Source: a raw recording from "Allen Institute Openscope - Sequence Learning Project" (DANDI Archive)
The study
Head-fixed mice on a running wheel passively watch three 2 s greyscale natural movie clips (A, B, C) while a multi-plane two-photon microscope images four visual cortical areas at two depths each. Random-order sessions come before and after training sessions, in which A-B-C is repeated for 50 min, then 20 min of random order. The collection was made to test predictive coding across areas.

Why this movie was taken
It is one excerpt of many, not chosen for its content and possibly uneventful. Awake female mouse 687158 (131 days; Cux2-CreERT2;Camk2a-tTA;Ai93), third A-B-C training session on record, 38 min in, repeats 377-387 of 500. Posteromedial visual cortex (PM), 170 µm deep. GCaMP6f in upper-layer excitatory neurons brightens when a cell fires. Left: fluorescence, fixed contrast. Right: same field as dF/F against each pixel's median in this clip, 0% (black) to +68% (white); flickering speckle is noise. 142 frames over 59.32 s, about 0.42 s apart, each averaging 4 raw frames; smoothed, motion-corrected by the authors. Pixels 1.19 µm. C is on at 0 s; A starts at 0.8 s, B at 2.8 s, C at 4.8 s, repeating about every 6 s without gaps. Recorded running speed is 0 throughout.

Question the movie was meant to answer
Does activity of cells in this field relate to the clips of the repeated sequence, and if so, how?

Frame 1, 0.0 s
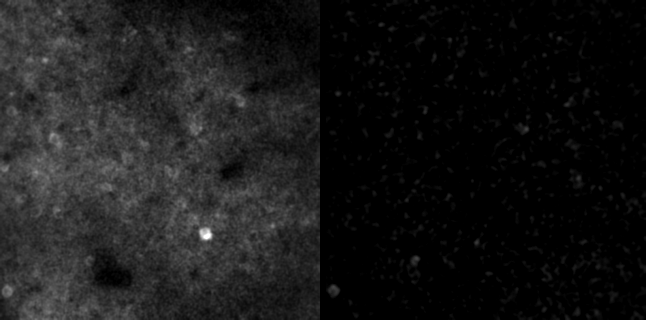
This field holds layer 2/3 excitatory neurons of PM, a higher visual area that in other work receives input from primary visual cortex and also feedback and state-related signals. When such a neuron spikes, calcium enters through voltage-gated channels, binds GCaMP6f and brightens the soma. The signal rises quickly but decays over hundreds of milliseconds, so a response can spill from one clip into the next. Faint rings mark somata whose sensor fills the cytoplasm but is excluded from the nucleus. The haze between them comes from dendrites, axons and out-of-focus cells, and the dark gaps are probably blood vessels. The experiment asks whether cells fire at a fixed phase of the well-practised A-B-C cycle, which could reflect visual tuning or, harder to separate here, learned expectation.

Now, with clip C on and the mouse still, the population is mostly quiet, as expected for sparse upper-layer firing. A cell at the lower-left edge of the field is modestly above its own median, and a neighbour and a few others are more weakly raised, so they may have fired recently. The brightest soma shows almost no dF/F, so its brightness is near its usual level, probably from strong expression or a high resting calcium level. One moment cannot link any of this to C.

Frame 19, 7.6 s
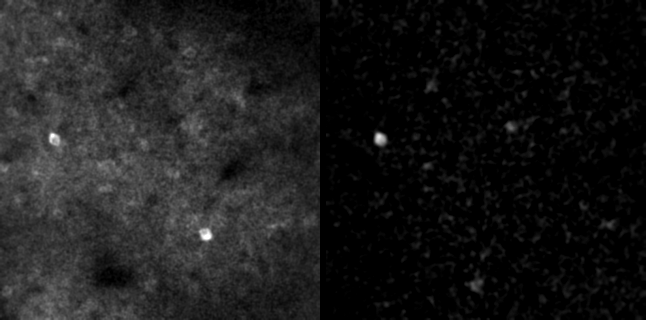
Different small groups of neurons fire at different moments, and one may follow clip A. A ring-shaped soma on the left side is weakly raised about 0.5 s into the first A, and weakly again early in B (3.4 s). At 7.2 s, about 0.4 s into the next A, it becomes intensely bright in one step and its radiating dendrites light up, fitting a strong burst with back-propagating spikes. By 7.6 s the dendrites are dark and the soma is already decaying. The cell at the lower-left edge is raised late in C in both cycles, strongly at 0.4 s and weakly at 6.3 s, but also near the end of A, so it is less selective.

Other activity did not repeat at the same phase. A cell below the A-phase soma fired strongly, with short processes, at 0.8 s, too close to A onset to be safely credited to A, and was dark by 1.7 s. A right-edge cell peaked at 2.1 s, about 1.3 s into A, followed by several weaker ones; the tissue hardly moves sideways, so this is probably real firing. All had faded by 3.8 s, in B. The brightest soma stays flat, fitting steady high fluorescence. Two cycles cannot separate tuning, expectation and chance.

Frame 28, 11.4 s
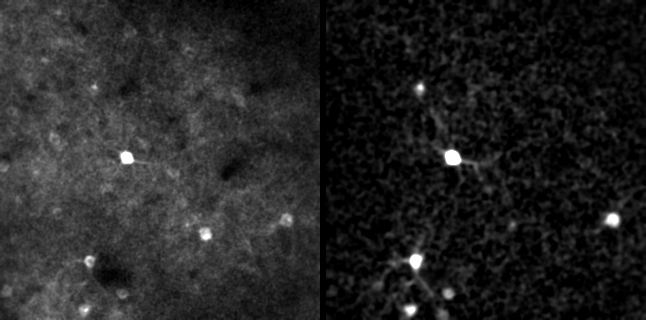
Several neurons fire strongly and nearly together about 0.6 s into C, the most coordinated activity so far. At 10.9 s, just after C began, they were near baseline; by 11.4 s a central-left soma, one beside the probable vessel, a right-side cell and two smaller sources are bright. So fast a rise suggests bursts of spikes. Thin dendrites light up around the two brightest somata, probably because back-propagating spikes open calcium channels there. The neuropil also rises slightly, hinting at shared input. The brightest steady soma barely changes, which argues against a focus shift.

Before this, small groups took turns: the A-phase soma faded by 8.4 s as an upper-right cell rose, then a bottom-edge cell was active early in B and quiet by 10.1 s. A lower cell peaked at 10.9 s, too soon after C onset to be safely credited to C, and is already fading.

The burst could be a response to C, an expectation or an internal state change despite stillness; recurrence near 17.4 s would favour a sequence-linked response.

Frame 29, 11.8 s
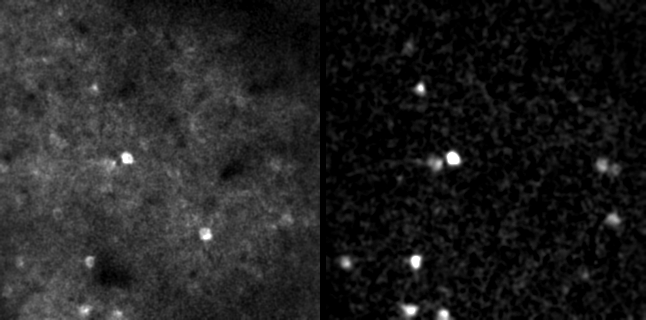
The burst is passing to other neurons rather than ending: about 1 s into C, some first responders are decaying as a second group rises. The right-side cell has lost much of its signal in one 0.4 s step, so it probably stopped firing soon after a brief burst. The cell beside the vessel stays high in dF/F but is dimmer in raw fluorescence, so it too is probably past its peak. The central-left soma is still near its maximum, and the two smaller first responders, above it and near the bottom edge, have not fallen at all.

The dendrites of the two brightest cells have almost vanished while their somata stay bright. Thin processes generally clear calcium faster because they have more membrane per volume, which fits one brief volley of back-propagating spikes. The neuropil rise has roughly halved but persists, so shared input is probably weakening rather than over.

Newly active are a cell touching the central-left soma, with its own faint process, a lower-left cell and a right-side pair; a bottom-edge cell has strengthened. Staggered firing could track changing content within C, or spread through local connections. One cycle cannot separate these.

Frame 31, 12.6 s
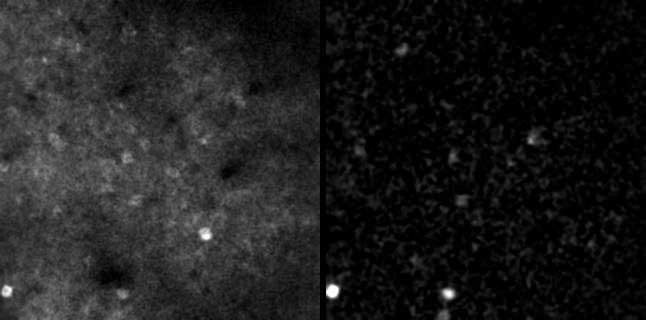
The C-phase burst is ending about 1.4–1.8 s into the clip, and activity has narrowed to a few cells. The central-left soma and the one beside the vessel dim over two steps toward baseline, as expected when spiking stops and calcium is pumped out. The cell touching the central-left soma and the right-side pair lost nearly all their signal within one step, so they probably fired only a few spikes.

The lower-left edge cell instead jumps from quiet to very bright at 12.2 s and stays high. It is the cell raised late in C in both earlier cycles, now more strongly, which makes it the best candidate so far for a sequence-linked response, despite its earlier rise near the end of A. The cell below the vessel also climbs through 12.6 s. It is the one that peaked at C onset (10.9 s) and had fallen by 11.8 s, so it has fired a second volley within the same C. Both rises precede A's onset at 12.8 s, so late-C content or anticipation of A could drive them; fixed order cannot separate these. Recurrence near 18.2 s would strengthen the link.

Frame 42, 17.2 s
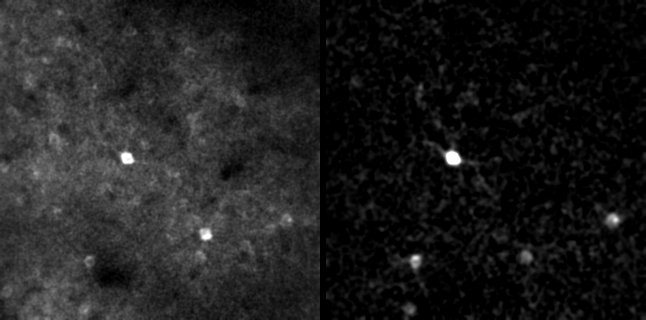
Most of the first C burst is being repeated one cycle later: about 0.4 s into C, the central-left soma and the cell beside the large vessel-like gap fire together again, joined by the same right-side cell and, more weakly, the two smaller responders above and near the bottom edge. The central-left soma was still quiet at C onset (16.8 s) and is very bright by 17.2 s, with its dendrites lit, again fitting back-propagating spikes; the cell beside the gap has a faint process. A cell just below the steadily bright soma is newly raised. Repetition of a whole group at one phase is stronger evidence for a sequence-linked response than any single cell, although none of these cells fired in the C that began at 4.8 s, so the response is unreliable.

The late-C cells showed no new firing in A: the one below the vessel was near baseline by 13.0 s, while the lower-left edge cell decayed until 13.9 s. The A-phase soma stayed at baseline throughout A, which weakens its link to A. Only single weak cells then fired, including a left-of-centre cell late in B (16.0 s) that was also active late in the previous B (10.5 s). Visual drive by C, expectation and fluctuating arousal all remain possible.

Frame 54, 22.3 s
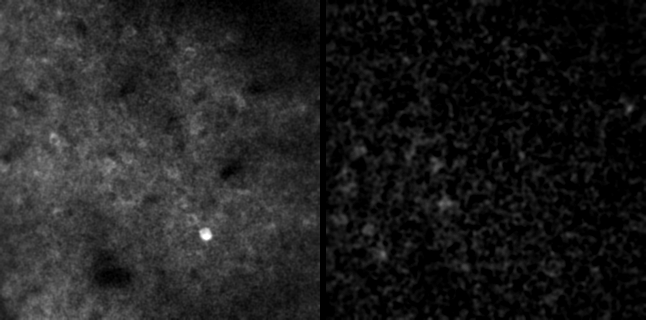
The repeated C burst peaks about 0.9 s into the clip and then dies away. At 17.7 s the cell beside the gap, the right-side cell and the two smaller responders above and near the bottom edge reach full strength alongside the central-left soma, and a bottom-edge cell joins, much as in the previous C. All but the central-left soma collapse within one 0.4 s step, so they fired brief volleys. The central-left soma lost its dendritic signal first, then dimmed to baseline by 18.9 s, so it probably stopped spiking within C and its calcium was cleared.

The lower-left edge cell fires around the C-to-A transition for the fourth time: weakly raised at 18.1 s, peaking at 18.5 s, late in C, and near baseline by 19.4 s. This strengthens its sequence link, although timing and strength vary. The faint rise at that edge near the end of A comes mostly from a neighbour just beyond it, which was also weakly raised around the two previous A-to-B transitions. Late-C content, anticipation of A and irregular firing all still fit. The A-phase soma shows no rise in A, further weakening its link. By 22.3 s, late in B, only weak, diffuse patches appear on the left, barely above noise.

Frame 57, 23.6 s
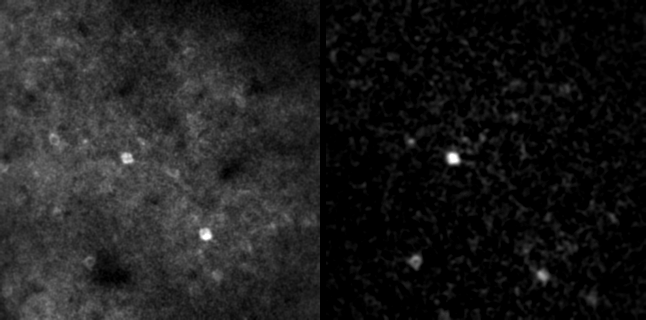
A small group of neurons fires within the first 0.8 s of C, so a third successive C has brought early activity after near silence. The population is quiet around C onset at 22.8 s and shows only faint patches at 23.1 s. By 23.6 s the central-left soma, the same one that fired in the previous two C clips, has jumped to very bright in a single step, probably from a burst of spikes. Its dendrites hardly light up this time and its soma signal spreads less, so it probably fired fewer spikes.

The ring-shaped cell bordering the large vessel-like gap also rises, more weakly than before; it is the same partner that fired beside the gap in both earlier bursts. A cell below the steadily bright soma, only marginally raised in the earlier bursts, joins, while the right-side and upper-left partners stay silent.

The neuropil stays flat, so a broad arousal wave is less likely than sparse, cell-specific drive. The timing favours a C-linked response with a stable core pair and changing partners, though tuning to C and learned expectation remain inseparable in this fixed order.

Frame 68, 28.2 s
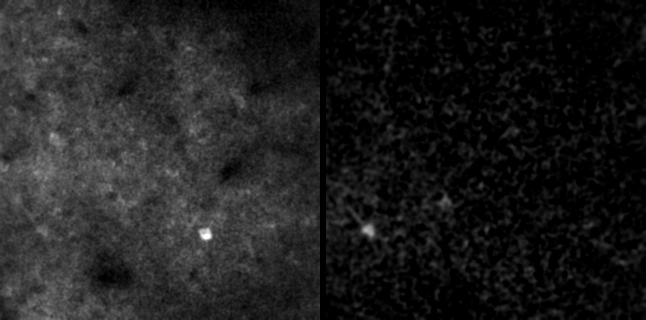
The lower-left edge cell fires at the end of C for a fifth cycle, which makes it the most consistent sequence-linked cell so far. It is quiet at 23.6 s, very bright at 24.4 s, about 1.6 s into C, and back near baseline by 25.2 s, so it probably fired one brief burst before A began. Late-C content, anticipation of A and chance timing remain inseparable. The two weaker early-C responders have already stopped. The central-left soma falls sharply by 24.0 s but rises again at 24.4 s before going quiet by A onset, so it probably fired a second, smaller volley late in C.

A soma between it and the steadily bright cell is raised only at 25.2 s, about 0.4 s into A. The population then falls nearly silent, and no left-side ring clearly responds to A.

Late in B, at 28.2 s, a lower-left neuron lights up with a straight process, probably a dendrite carrying back-propagating spikes, within a slight haze. It lies about 60 µm from the ring cell active in C and is a different neuron. It was also raised late in the B that ended at 10.8 s and faintly at 22.3 s, so it may have a weak late-B preference.

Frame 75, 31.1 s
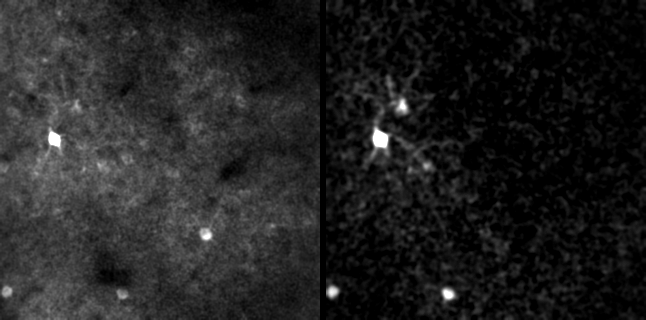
The core of the C response recurs: about 0.6 s into C, the central-left soma fires with the ring cell bordering the large vessel-like gap, as in the three previous C clips, so tuning to C content, or learned timing, looks likelier than chance. A cell below the steadily bright soma is also raised; it is not the one active there in the last C but a neighbour that fired two cycles ago. The weaker partners are gone by 30.3 s. The central-left soma dips at 29.9 s, then peaks at 30.3 s and falls by 30.7 s, so it again seems to fire two volleys within one C.

The lower-left edge cell fires for a sixth cycle, but in two episodes: one by 29.0 s, just after C onset, and a stronger one late in C that lasts into A. It therefore isn't confined to late C. The cell below the gap also strengthens late in C.

About 0.3 s into A, a left-side soma becomes intensely bright in one step, and its radiating dendrites light up, fitting a strong burst with back-propagating spikes. It is the A-phase soma, which burst at the same phase at 7.2 s, so its A link is unreliable rather than absent. The process-bearing cell faded by C onset, so its B-phase firing was brief.

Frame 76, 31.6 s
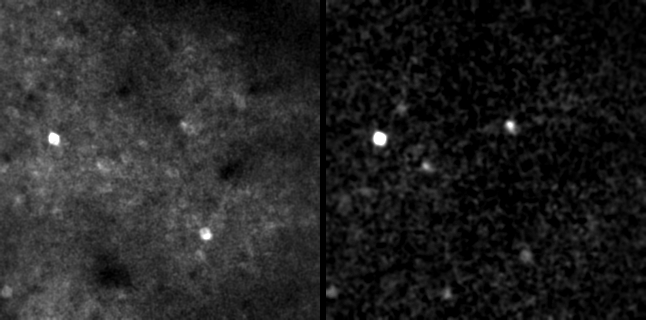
The left-side soma has probably stopped or slowed its spiking about 0.8 s into A, after a short burst. Its radiating dendrites have almost vanished in one 0.4 s step, while the cell body stays bright and loses its angular outline, consistent with faster calcium clearance in thin processes. The dF/F display is saturated at the soma, but its raw signal also remains strong, so how far it has decayed is unclear.

The neighbouring soma, active alongside it at 31.1 s, falls to about a third, suggesting a weaker or earlier volley; it was already rising late in C. The lower-left edge cell and the cell below the vessel also fade sharply, so their late-C firing ended around the C-to-A transition.

A neuron right of centre meanwhile jumps from baseline to bright. It was weakly raised at the same phase of A at 7.6 s. The cell below the steadily bright soma that fired in C at 17.2 and 29.4 s rises weakly, so it is not exclusive to C. The neuropil is also climbing, which hints at growing shared input. This handover could follow changing A content or be irregular firing; recurrence near 37.6 s would favour sequence-linked drive.

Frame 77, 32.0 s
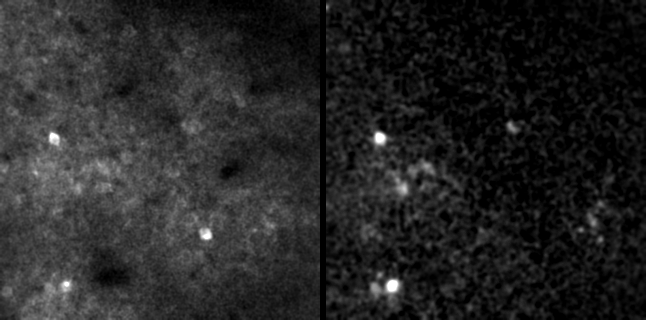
Activity passes to a new neuron about 1.2 s into A. A lower-left soma, left of the large vessel-like gap, jumps from baseline to very bright in one step, probably after a burst of spikes, while a cell beside it rises more weakly. It lies about 40 µm from the ring cell and farther from the process-bearing cell, so it is neither; its only earlier sign was a weak rise late in C at 6.7 s.

The neuron right of centre has lost about half its signal within 0.4 s, so its firing was brief. The left-side soma is now visibly decaying: its dF/F spot shrinks and its raw fluorescence dims, fitting calcium clearance after spiking slowed. The weak responder below the steadily bright soma is also fading.

Patches appear near the central-left cells and at the right, one of them probably a firing soma and the others weak somatic or neuropil signals, as the background across the field continues to rise. The steadily bright soma is almost unchanged, which argues against a focus shift. Changing A content could drive this handover, but irregular firing remains possible.

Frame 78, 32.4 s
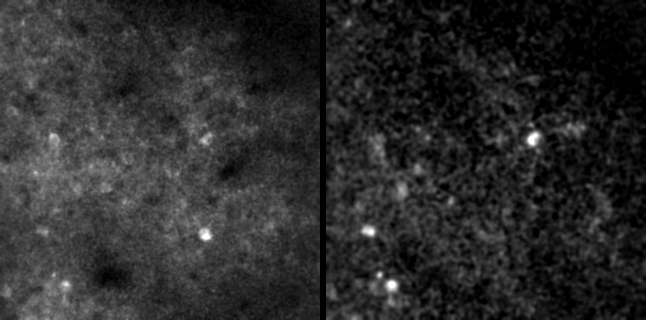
About 1.6 s into A, firing passes to yet another set of neurons while the neuropil brightens across most of the field, by roughly 13% over its usual level and more than in any earlier burst. No front is seen crossing the tissue at this frame rate, so broad shared input or a brief state change, despite the stillness, is likelier than local spread.

A soma between the probable central vessel and the upper field jumps from baseline to very bright in one step, probably after a burst of spikes. Its crescent shape fits sensor in the cytoplasm around a dark nucleus. It lies next to the neuron right of centre that fired at 31.6 s but is a separate cell. A left-side cell above the lower-left soma also climbs. It is the process-bearing neuron seen late in B, so it is not confined to that phase.

The intense left-side soma has dropped to a weak patch about 1.3 s after its peak, as expected once spiking stops and calcium is cleared. The lower-left soma stays high in dF/F but its raw signal has dimmed, so it is probably past its peak; its weak neighbour is fading, while a small spot beside them, perhaps a process, strengthens. Such firing could follow changing A content or be irregular; recurrence near 38.4 s would favour the former.

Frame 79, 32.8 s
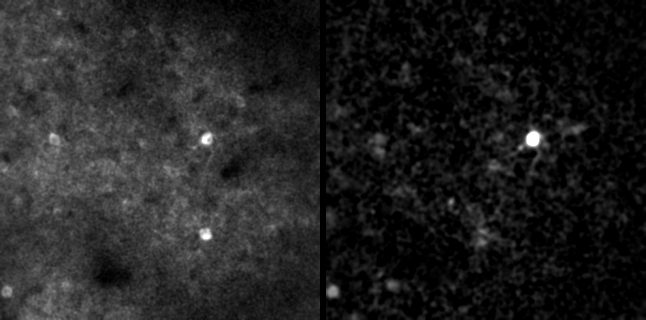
The neuron above the probable central vessel keeps firing as A gives way to B, while its late-A companions fade and the field-wide neuropil rise shrinks by more than half. Its soma brightens further in both dF/F and raw signal, and a short process and a thin descending one stand out more clearly, so calcium is probably still being driven in by a sustained burst with back-propagating spikes. The rise began before B, so B did not start it; late-A content, anticipation of B or irregular firing could.

The left-side cell above the lower-left soma loses nearly all its signal within one step, and the lower-left soma loses about two thirds, fitting brief volleys. The edge cell at lower left, active around several C-to-A transitions, brightens again near the end of A, as it did at about 2.5 s. It is therefore clearly not C-specific; it may respond to two phases or simply fire often. A diffuse patch beside the steadily bright soma is too weak to call a cell response.

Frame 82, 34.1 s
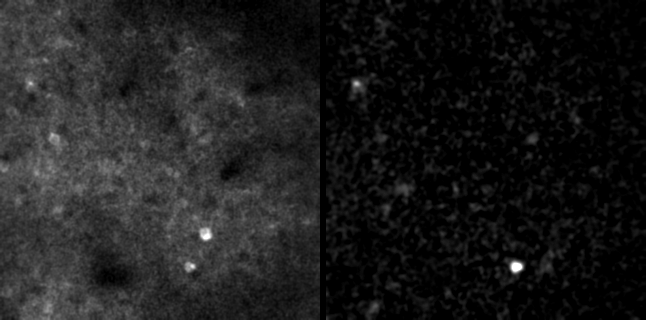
Firing moves quickly between a few neurons during the first 1.3 s of B, with no shared surge. The neuron above the probable central vessel loses its dendritic signal by 33.2 s, then its soma dims to a faint trace by 34.1 s. It probably stopped spiking near B onset, so its burst belongs to the A-to-B transition rather than to B.

The lower-left soma that fired late in A, weakly raised at 32.8 s, jumps to very bright about 0.4 s into B and is gone by 34.1 s, so it fired a second brief volley. A small cell upper right of the vessel is weakly active alongside it; it also fired late in A at 8.0–8.4 s.

A neuron just below the steadily bright soma then climbs in two steps to very bright, probably from accumulating spikes, as an upper-left soma appears. It sits among, but is distinct from, the two cells in that area that fired during C, and it was not active in any earlier C, so its firing here, 0.7 s before C at 34.8 s, does not bear on their tuning. Irregular firing or B content would fit.

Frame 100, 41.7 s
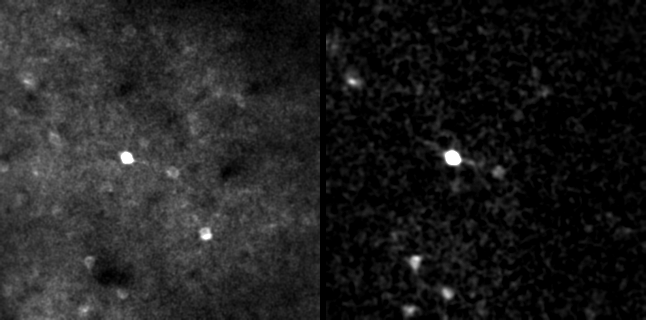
The core C pair fires again: about 0.8 s into C, the central-left soma is intensely bright with dendrites extending from it, fitting a strong burst with back-propagating spikes, and the ring cell beside the large vessel-like gap joins it. The soma was already very bright 0.4 s earlier without lit dendrites, so the burst probably strengthened. Weaker signals appear near the bottom edge, beside the central vessel and in the upper left. In the previous C the central-left soma gave only a trace at 35.3 and 36.2 s, so that was a true miss: its C link is recurrent but unreliable.

The cell below the gap rose at the start of both C clips (34.9 and 40.8 s) and stayed active until 0.2 s into A in the first, as it did at C onset at 10.9 s. Its earliest rise is almost too soon for a visual response to C. The lower-left edge cell fired late in C for a seventh cycle and stayed high until 37.4 s, about 0.6 s into A.

Late in A, at 38.3 s, a left-edge cell and the cell upper right of the central vessel fired strongly, the latter at the phase seen at 8.0–8.4 s. Three neurons then fired late in B; one of them had also done so at 10.5 and 16.0 s. C content, learned timing and fluctuating excitability remain possible.

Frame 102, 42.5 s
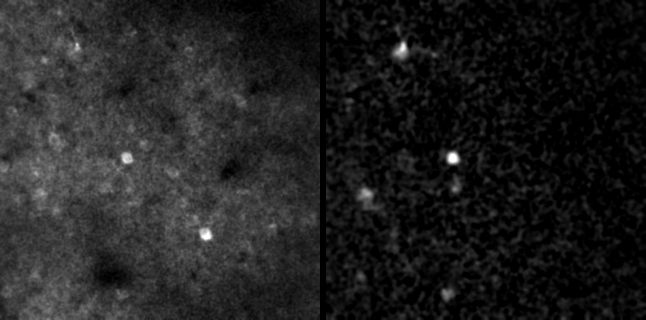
The C response is ending and a second set of neurons starts firing before A begins at about 42.8 s, much like the handover within C at 11.8 s. The central-left soma loses its dendritic signal by 42.1 s, then its body dims to a ring in raw fluorescence, so it probably stopped firing and is clearing calcium. The ring cell beside the large gap and the upper-left responder drop to baseline in one step, fitting weaker volleys, while one bottom-edge cell fades more slowly.

A small elongated source just below the central-left soma peaks at 42.1 s, as that soma fades, so it is probably a separate cell or its process. By 42.5 s, 1.7 s into C, a neuron near the top left has fired with thin processes, and a left-side soma is moderately raised. Late-C content, anticipation of A or irregular firing could drive them. The lower-left edge cell shows no clear rise yet, a possible miss in its recurring pattern.

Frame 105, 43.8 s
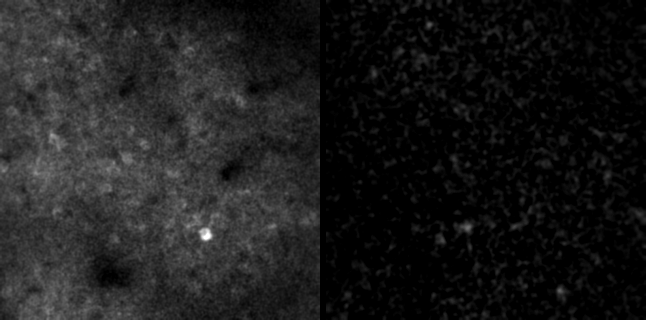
The C-phase activity shuts down at the C-to-A boundary, and the field is nearly silent 1 s into A. The central-left soma drops to a faint trace by 42.9 s and is gone by 43.3 s, as expected once spiking stops and calcium is cleared. The top-left neuron also loses its processes and then its soma signal, so its late-C burst was brief and did not carry into A. The left-side soma raised late in C is already at baseline by 42.9 s.

New activity in A is sparse and short: a lower-right edge source appears only at 42.9 s, then a weak patch and a point smaller than a soma, perhaps a dendrite, in the upper left at 43.3 s. Only faint patches remain at 43.8 s, so there is no sign of a population response to A onset.

The lower-left edge cell stays quiet through the transition, making the suspected miss likely. Its sequence link is therefore probabilistic, whether driven by clip content, anticipation or fluctuating excitability.

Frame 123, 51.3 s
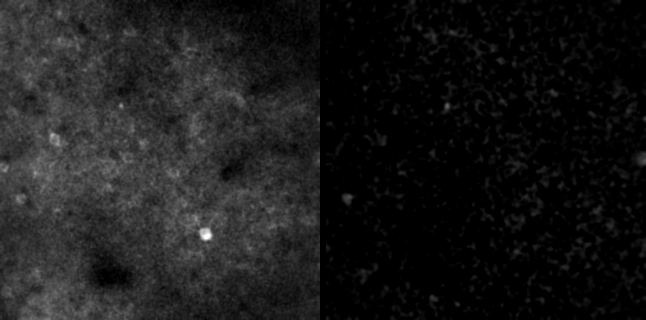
The most reproducible part of the C response returns: about 0.6 s into C, at 47.5 s, the central-left soma and the ring cell beside the large vessel-like gap are both intensely bright. Short processes near both fit strong bursts with back-propagating spikes. The same pair fired in the previous C and in four of the five before it, while activity elsewhere is weak, which favours drive to particular cells over a general arousal surge. The ring cell is fading by 48.0 s, but the central-left soma brightens again at 48.4 s with three other cells, a late-C second volley like those at 24.4 and 30.3 s. Both are at baseline by A onset at 48.9 s, so the firing was confined to C.

A small cell just above the gap fires around C onset (46.7–47.1 s), as it did at 40.8 s. Outside C, firing is sparse: an upper-left cell at B onset, then the left-of-centre cell that has fired late in several earlier B clips (46.3–46.7 s), and in the next A the cell upper right of the central vessel at 50.1 s, at nearly the same phase as at 8.0 and 38.3 s. By 51.3 s only weak spots remain. The lower-left edge cell stays at baseline through the C-to-A boundary, a second miss in a row. C content and learned timing remain inseparable.

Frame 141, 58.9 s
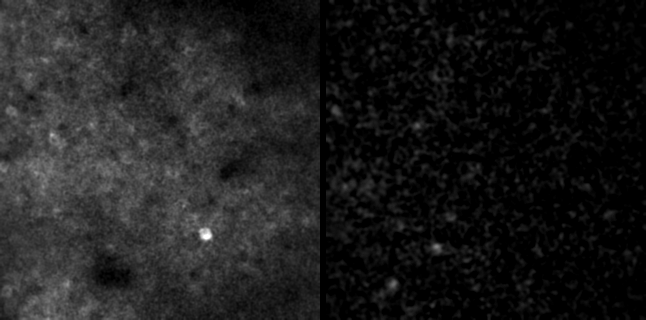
The core C pair fires again: 0.5 s into C, at 53.4 s, the central-left soma is very bright and the ring cell beside the large vessel-like gap is moderately raised. Neither shows clear dendrites, so the bursts were probably smaller than at 47.5 s, and by 53.9 s the ring cell is dark and the central-left soma has lost most of its signal. It rises again at 54.3 s, another small late-C volley. The pair has now fired together in seven of nine complete C clips, so drive linked to C, with variable strength, fits better than chance.

The small cell just above the gap fires strongly at 53.0 s, right at C onset and before the pair. The central-left soma is quiet by 54.7 s. Early in A, two upper-left cells and a lower-right edge source are raised; that edge source also appeared at the two previous C-to-A boundaries. All fade by late A, and B is almost silent. The lower-left edge cell again shows no rise.

At 58.9 s, two weak sources near the gap appear almost at C onset. One is the same small cell, now active around four C onsets in a row, which is probably too early for a visual response to C; late-B content or anticipation could explain it. The fixed order still cannot separate clip tuning from expectation.

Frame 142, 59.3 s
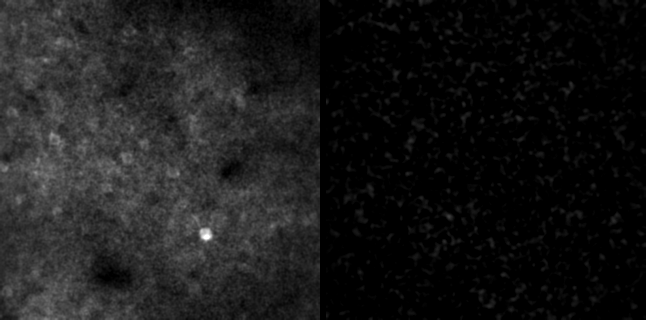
The population falls almost completely silent about 0.5 s into the tenth C onset. The two weak sources near the large vessel-like gap drop to baseline within one step, so they probably fired only a few spikes around C onset, and neither developed into a C response. A small faint source above them leaves only a trace barely above noise. The ring-shaped somata look slightly crisper in raw fluorescence because the haze between them has dimmed; they show no dF/F rise, so they are not firing.

The central-left soma and the ring cell are not active yet. In earlier clips the soma's rise was seen between about 0.3 and 0.8 s into C, so the recording ends too early to call this a miss.

Overall, this pair offers the best evidence for sequence-linked firing, with both cells active in the same seven of nine complete C clips. The lower-left edge cell recurred around C-to-A in the first seven cycles, then lapsed. A few weaker cells recurred late in A, late in B or at C onset; most other firing was sparse and irregular. Fixed order in this recording leaves clip tuning and learned expectation unseparated; random order is needed to part them.

